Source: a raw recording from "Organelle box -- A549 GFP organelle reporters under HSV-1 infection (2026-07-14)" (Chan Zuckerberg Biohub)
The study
Live human lung adenocarcinoma cells (A549), each well carrying one GFP-tagged organelle marker, are left uninfected or infected with mCherry-tagged herpes simplex virus 1 (HSV-1) at MOI 3, and imaged every 3 h on a spinning-disk confocal.

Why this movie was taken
It is one of 18 uninfected control fields for this marker (wells A3, B3), to compare with 32 infected fields; it was not chosen for what it shows. Four panels of one field: top left, GFP, labelled ATG101 (autophagosome formation sites), but the archive's name is doubtful and the line may have been swapped with EDC4 (P-bodies); top right, label-free phase, one plane; bottom left, the virus's mCherry channel, one plane, no virus added here; bottom right, Hoechst (DNA), one plane. GFP is a maximum projection that may not span the whole cell depth. Seven frames, 0 to 18 h after virus was added to the infected wells; 0.351 µm per pixel. Fluorescence has gamma 0.7 and fixed contrast; bright parts can saturate. Bleaching, drift and focus are uncorrected. Cells can move, divide or detach unseen between frames.

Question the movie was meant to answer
Without virus, how do the GFP pattern, the cells and their nuclei look over 18 h, and does anything change?

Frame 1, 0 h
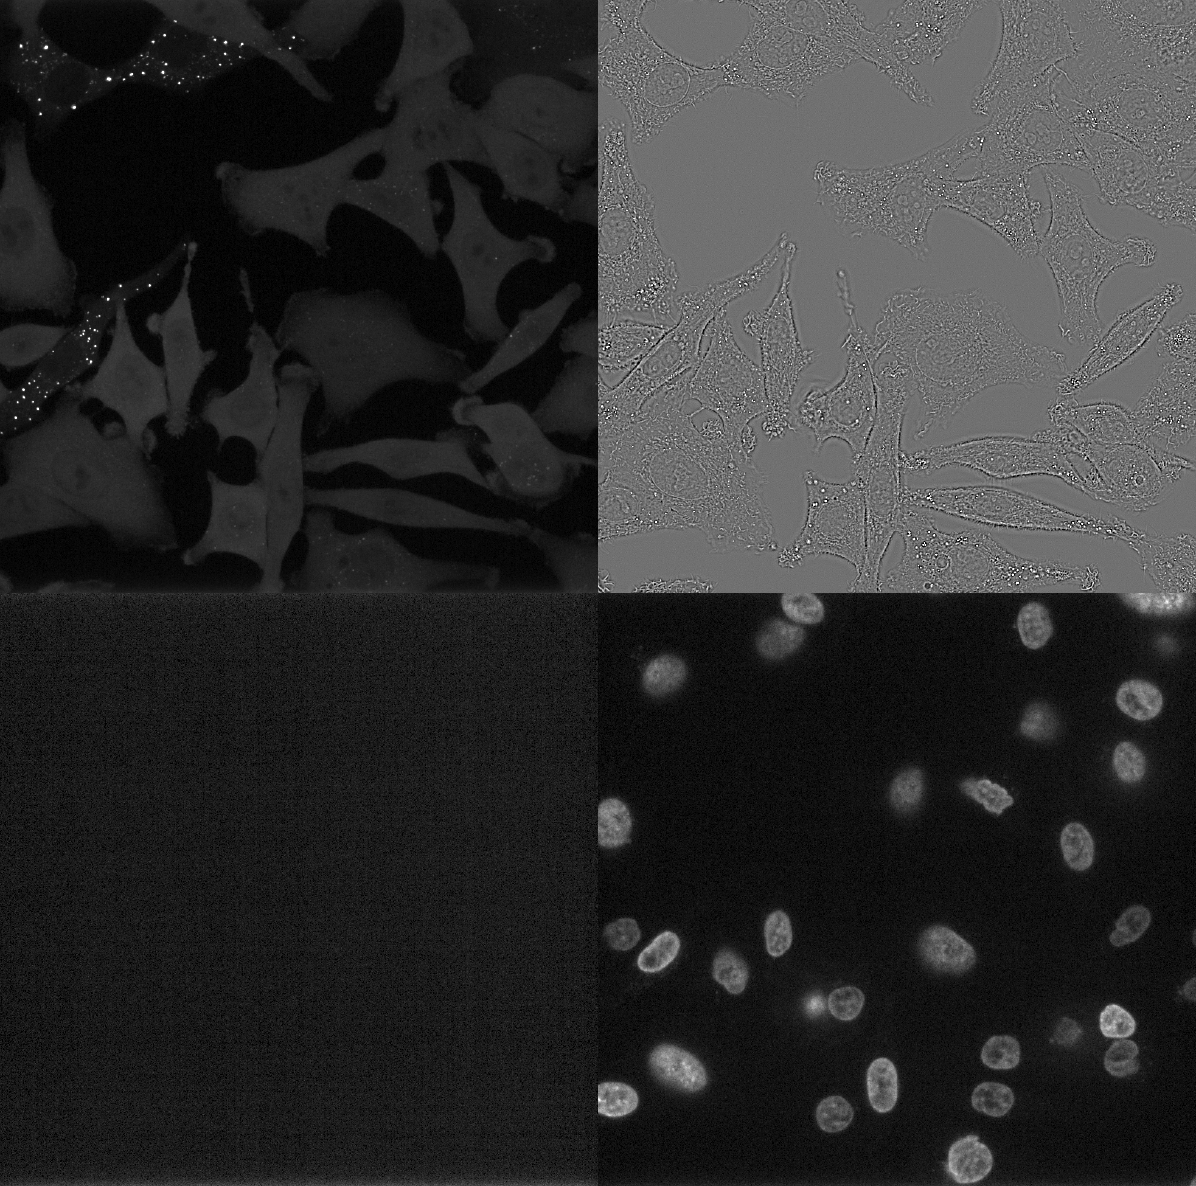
These are A549 lung carcinoma cells without virus, the baseline for judging what HSV-1 does to a GFP-tagged structure. ATG101 belongs to the ULK1 complex that starts autophagy; in other work it is mostly diffuse in fed cells and gathers at forming autophagosomes when autophagy is induced. EDC4 scaffolds P-bodies, cytoplasmic mRNA-protein condensates that are often present without stress. The control asks how much pattern, shape and cell number drift on their own.

The population is already split. Most cells hold the tagged protein as a dim, diffuse pool with at most faint specks, whereas a few, in the upper-left group and one elongated cell at the left, carry dozens of bright cytoplasmic puncta. A third, intermediate pattern sits in the upper-right corner, where a very large cell with an outsized nucleus holds little diffuse protein and many small scattered puncta. The split could reflect different expression or autophagy levels, or a mixture of two lines; shape alone cannot separate autophagy sites from P-bodies.

The cells are subconfluent, spread or spindle-shaped and attached, with open space to migrate and divide into. Most nuclei are smooth ovals with textured chromatin and dark, probably nucleolar, areas, as in interphase. One is crumpled in a still-spread cell, so probably deformed or damaged rather than mitotic, and one at lower right is cleft. A compact, blurred DNA body beside a round nucleus, and a dim one beside the cleft nucleus's cell, may be dying cells' remnants. The mCherry channel shows only background, as expected without virus.

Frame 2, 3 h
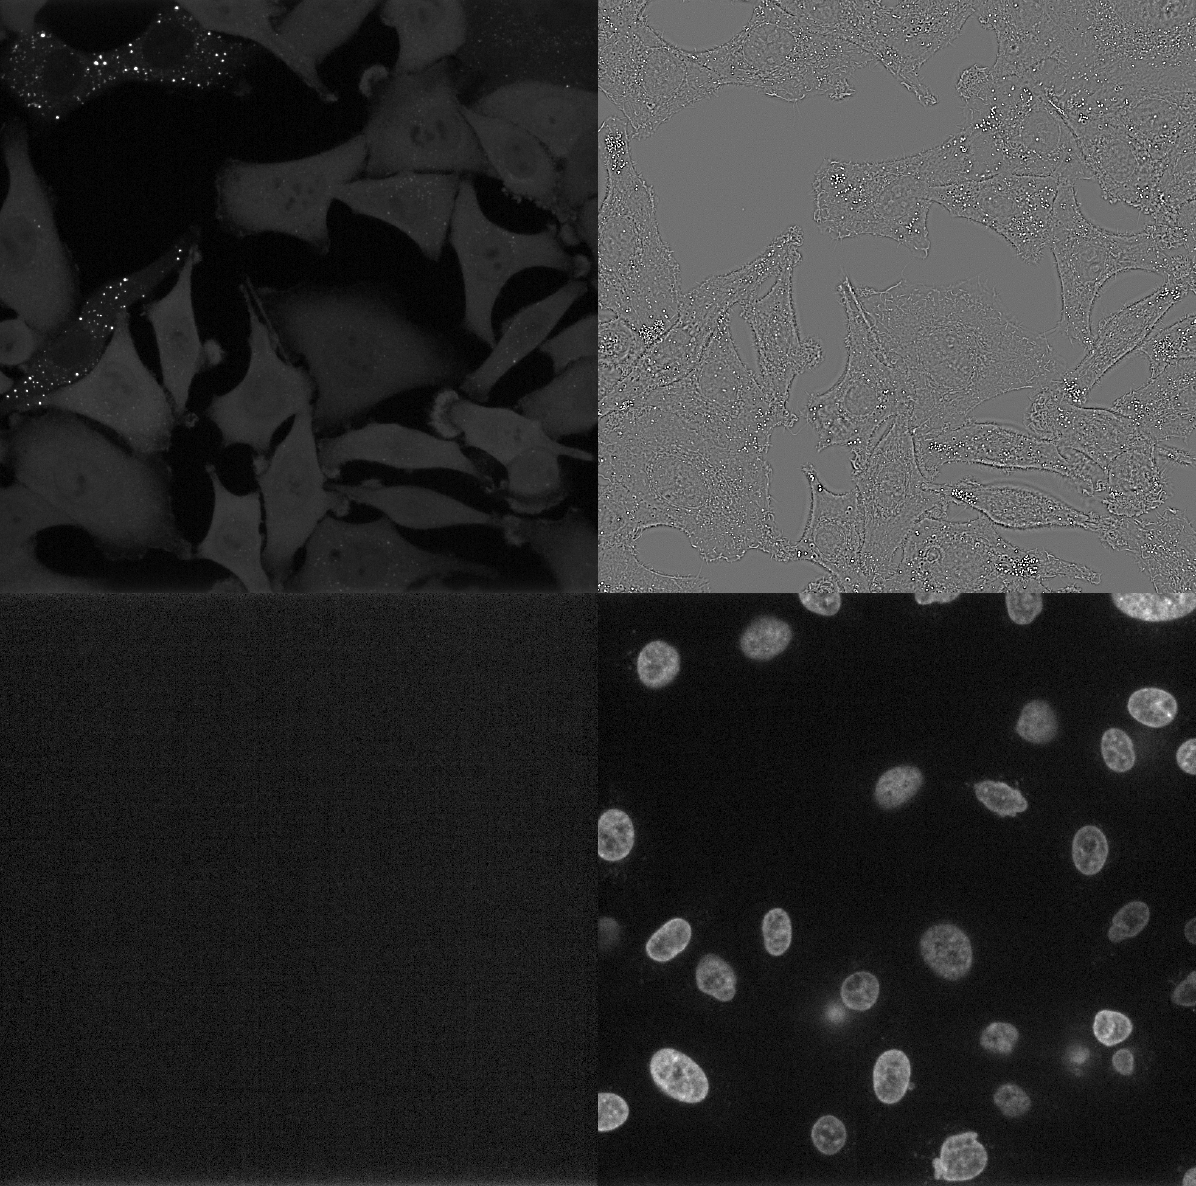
Over these 3 h the uninfected cells keep crawling and remodelling contacts without visible division. A gap between the two neighbours in the upper centre closes, a narrow cell low in the field becomes shorter and broader, and another at lower right carries a fan-like, probably ruffling, edge.

The GFP split holds: the upper-left group and the elongated left cell keep their many bright puncta, while most others stay diffuse. Individual puncta cannot be followed across 3 h, so steady abundance could hide turnover. Punctate cells have nuclei darker than their cytoplasm, whereas many diffuse cells show signal in the nucleus with dark, nucleolus-like spots. That difference fits two tagged lines, with EDC4 P-bodies in the punctate cells, but does not prove it.

The crumpled nucleus is smoother though still pointed, favouring partly reversible deformation over progressive death. Sharper chromatin elsewhere is probably a focus change. The compact DNA body remains beside its nucleus. The dim body at lower right, lying where little tagged protein is seen, now has a hazy bright centre and granules, so it is probably a second dead cell's remnant; the neighbouring cleft nucleus shows only a small oval section, perhaps because it has tilted in the plane. mCherry stays at background.

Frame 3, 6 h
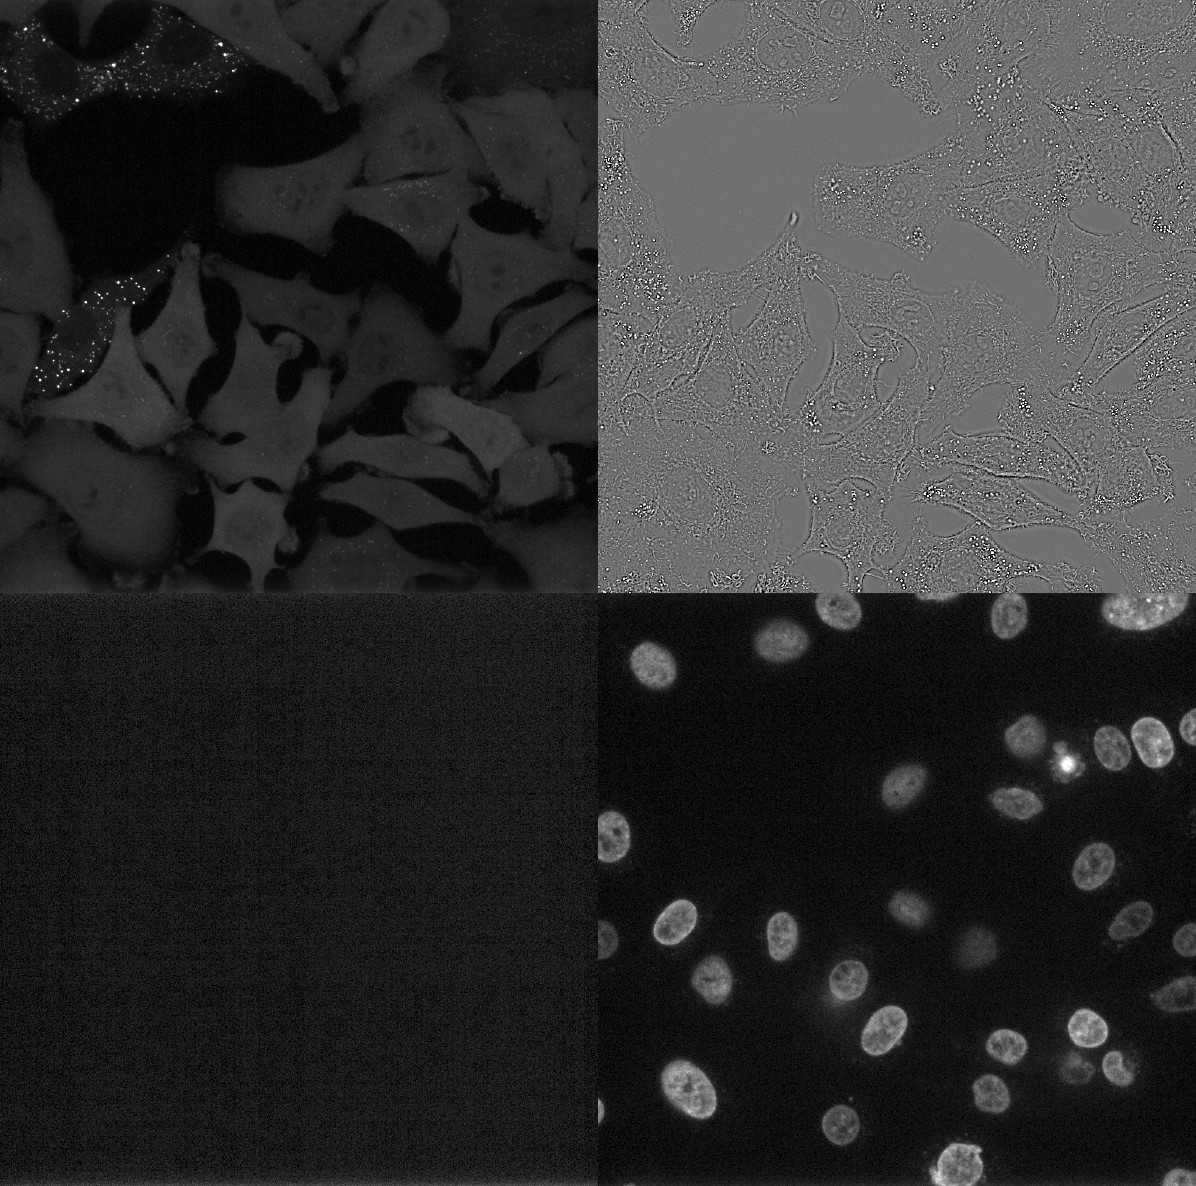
The uninfected culture is still growing: the large, thinly spread cell in the centre has probably divided. Its single broad nucleus has given way to two smaller, dimmer ones, each in its own, smaller cell. Mitosis and respreading fit within 3 h, although mitosis itself was not caught, and arrival of a neighbour is a less likely alternative.

A new, intensely stained DNA body with small lobes lies among the upper-right cells, looking apoptotic. The nuclei around it all appear accounted for, so it may be a remnant that settled there. The older compact body has faded to haze, perhaps by leaving focus.

The punctate cells keep their puncta as the elongated one shortens and broadens. The mostly diffuse cell with the formerly crumpled nucleus shows clearer small puncta, while that nucleus becomes smoother, supporting recovery. These specks could be new assemblies or simply better captured in depth; they show that the GFP split is not absolute. mCherry remains at background.

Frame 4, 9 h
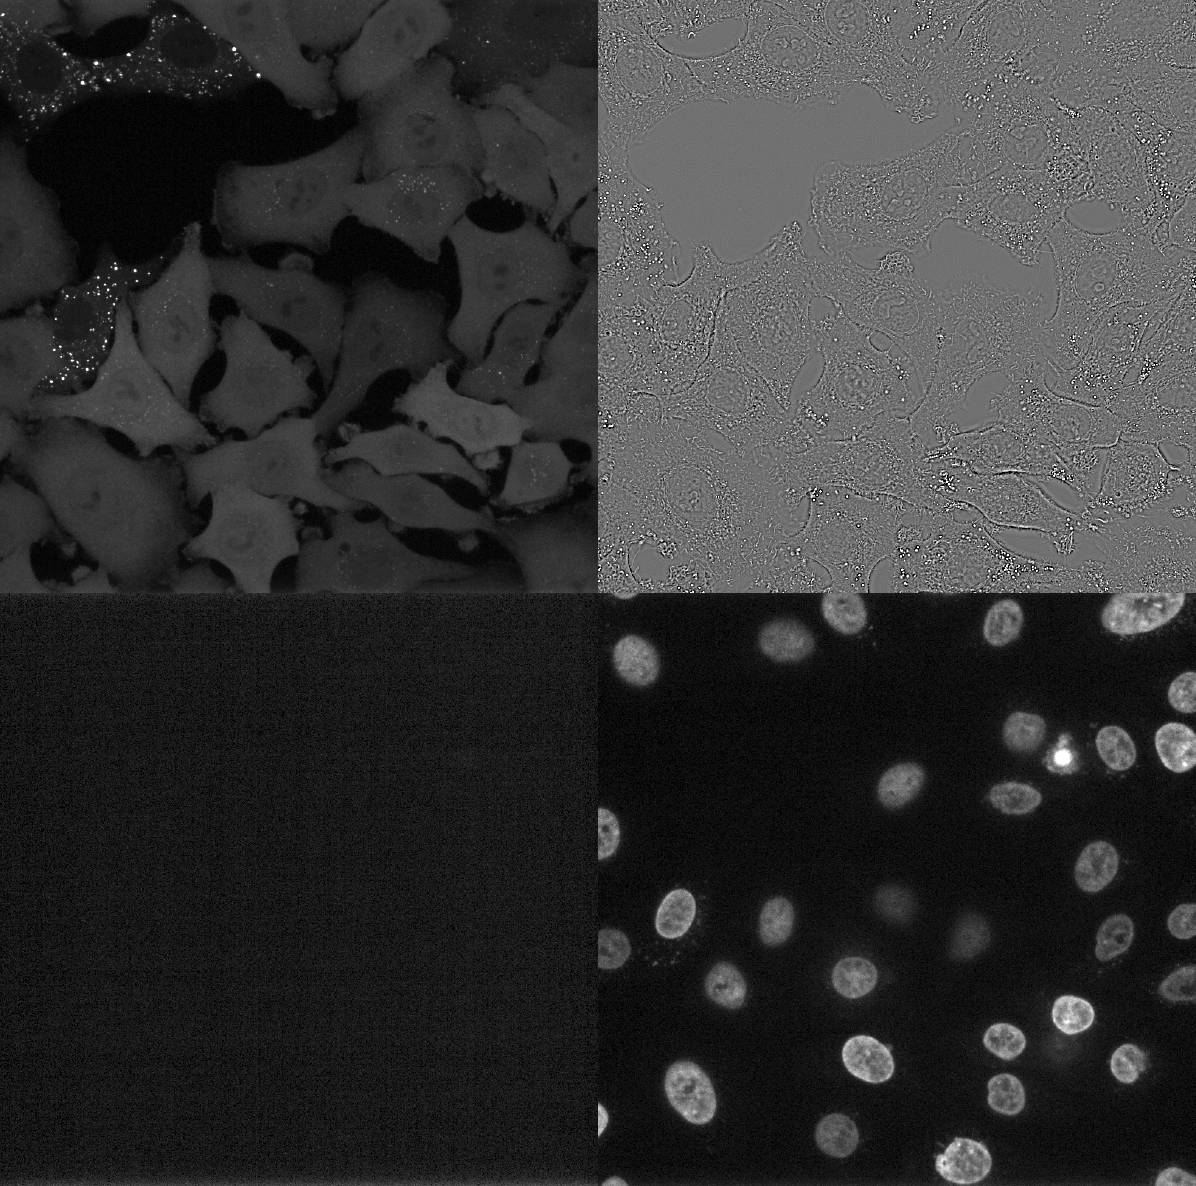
The tagged protein rises across the uninfected culture in these 3 h: the diffuse signal brightens by about a third, in diffuse and strongly punctate cells alike, while cell-free areas stay dark. More tagged protein per cell is possible, but so near-uniform a rise could also come from projection depth or illumination.

The cells meanwhile spread and rearrange contacts, with no clear division or new death. Two lower-centre neighbours move their nuclei apart, and the upper one becomes a compact polygonal cell, probably through renewed adhesion and contractility. Cells also bridge the channel that joined the upper-left space to the central gap, and the main space shrinks by about a sixth, so ordinary spreading is slowly filling it.

The GFP split persists. The mostly diffuse cell in the upper centre has clearer specks clustered over or around its nucleus, and several other diffuse cells gain specks too, though a brighter pool makes faint specks easier to see. Its formerly crumpled nucleus is now a smooth oval, further supporting recovery. Clustering alone does not distinguish autophagy sites from P-bodies.

The two probable daughter nuclei remain separate but blurrier, more likely leaving focus than losing DNA. The upper-right DNA body persists with an intense core, consistent with a condensed apoptotic remnant; surrounding nuclei remain intact. mCherry stays at background.

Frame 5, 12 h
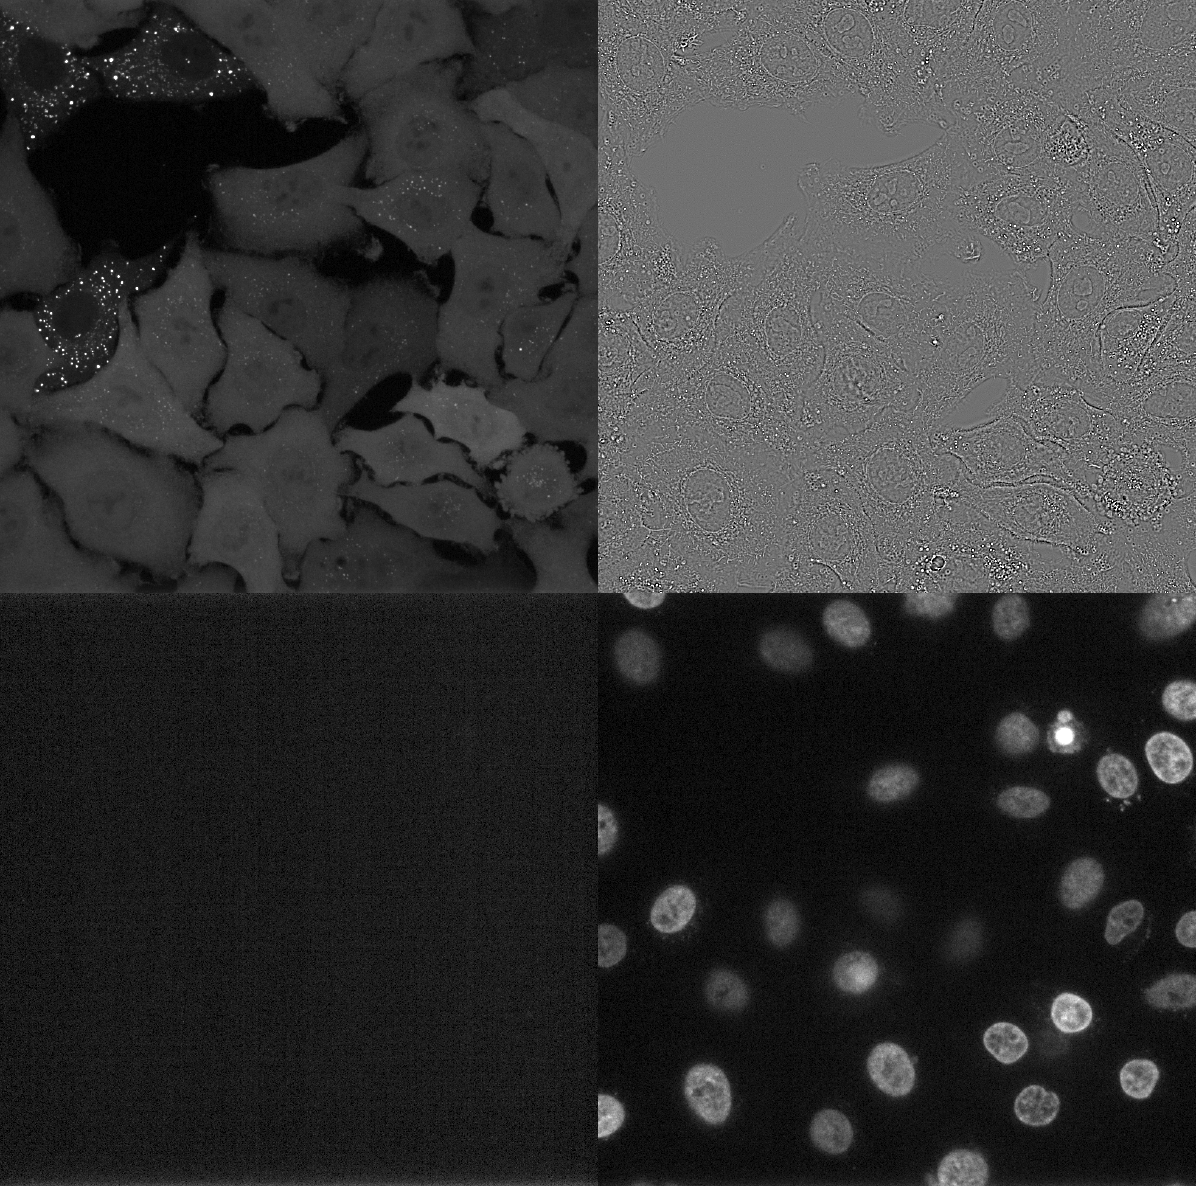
The uninfected cells are spreading into a more continuous sheet, with no clear division or new death. Lower-centre neighbours broaden and narrow the spaces between them, and the upper-left space shrinks by roughly a seventh, consistent with ordinary protrusion and adhesion. A small cell at lower right instead becomes rounder, granular and fringed. Its nucleus remains smooth and textured, so this is probably contraction or ruffling; early mitotic rounding or stress cannot be excluded.

The diffuse GFP pool rises again, by about a tenth. Fine puncta are now visible in more of the diffuse cells, including that rounded cell and a spindle-shaped cell beside it, and the brighter specks roughly double in number. They remain in the upper-centre cell. This outpaces the brighter pool, so some assembly may be increasing without virus, but thickness and focus could contribute. The left punctate cell broadens, with puncta surrounding its dark nucleus.

The upper-right DNA body now has a dense core, a grainy surround and a separate bead, supporting an apoptotic remnant, perhaps engulfed. One central nucleus becomes brighter and hazier without condensed chromosomes, probably from focus or overlapping DNA. mCherry stays at background.

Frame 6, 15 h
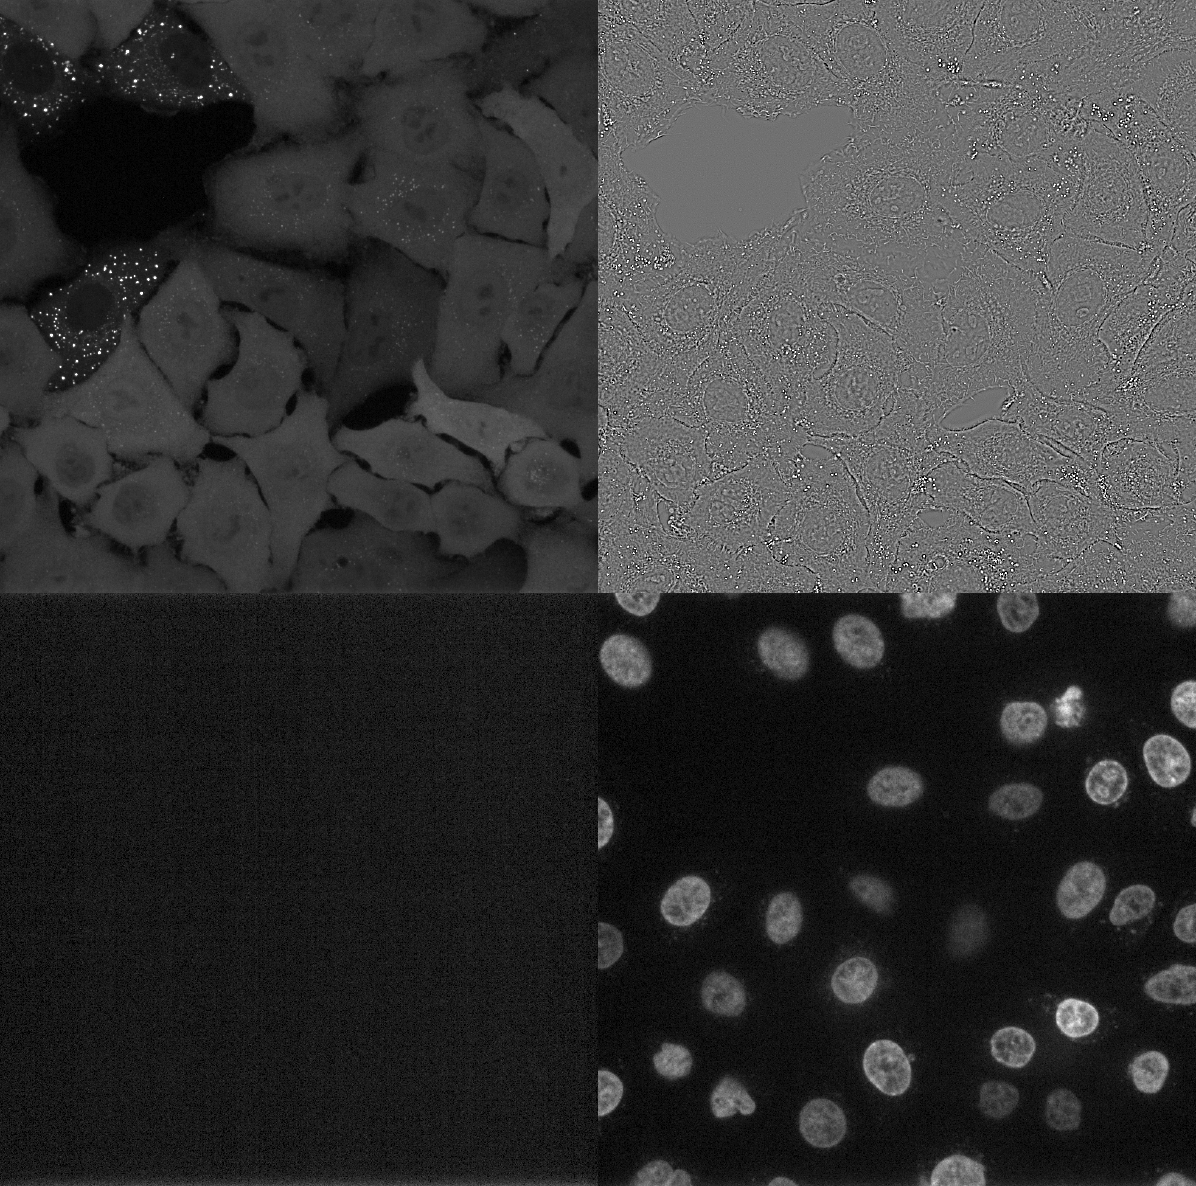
The uninfected population is still proliferating: two cells have probably divided since 12 h. The broad lower-left cell and its single large oval nucleus are replaced by two smaller cells with smaller nuclei, one lobed, as expected when a nucleus has recently re-formed after mitosis. At lower right, a cell with a notched nucleus gives way to two adjoining cells with smaller, dimmer nuclei. Mitosis itself fell between frames. The lower-left pair is almost purely diffuse, like its parent, but the lower-right parent carried a cluster of fine specks that its daughters nearly lack. P-bodies dissolve around mitosis and are fewer in daughters [PMC3534667], which would fit, but specks also fade in cells that did not divide.

Across the diffuse cells the fine specks fall in number while the diffuse pool stops rising, so the earlier gain was at least partly transient, or focus has changed. They persist in the upper-centre cell, and the strongly punctate cells keep bright puncta.

The rounded cell loses its fringe and keeps one nucleus, so the fringe was transient and mitotic rounding is now unlikely. Cells also close the narrow arm of the upper-left space, though its main part stays open. The apoptotic remnant loses its intense core and becomes irregular, perhaps through breakdown or defocus. The hazy central nucleus is now sharply textured, supporting the focus or overlap explanation. mCherry stays at background.

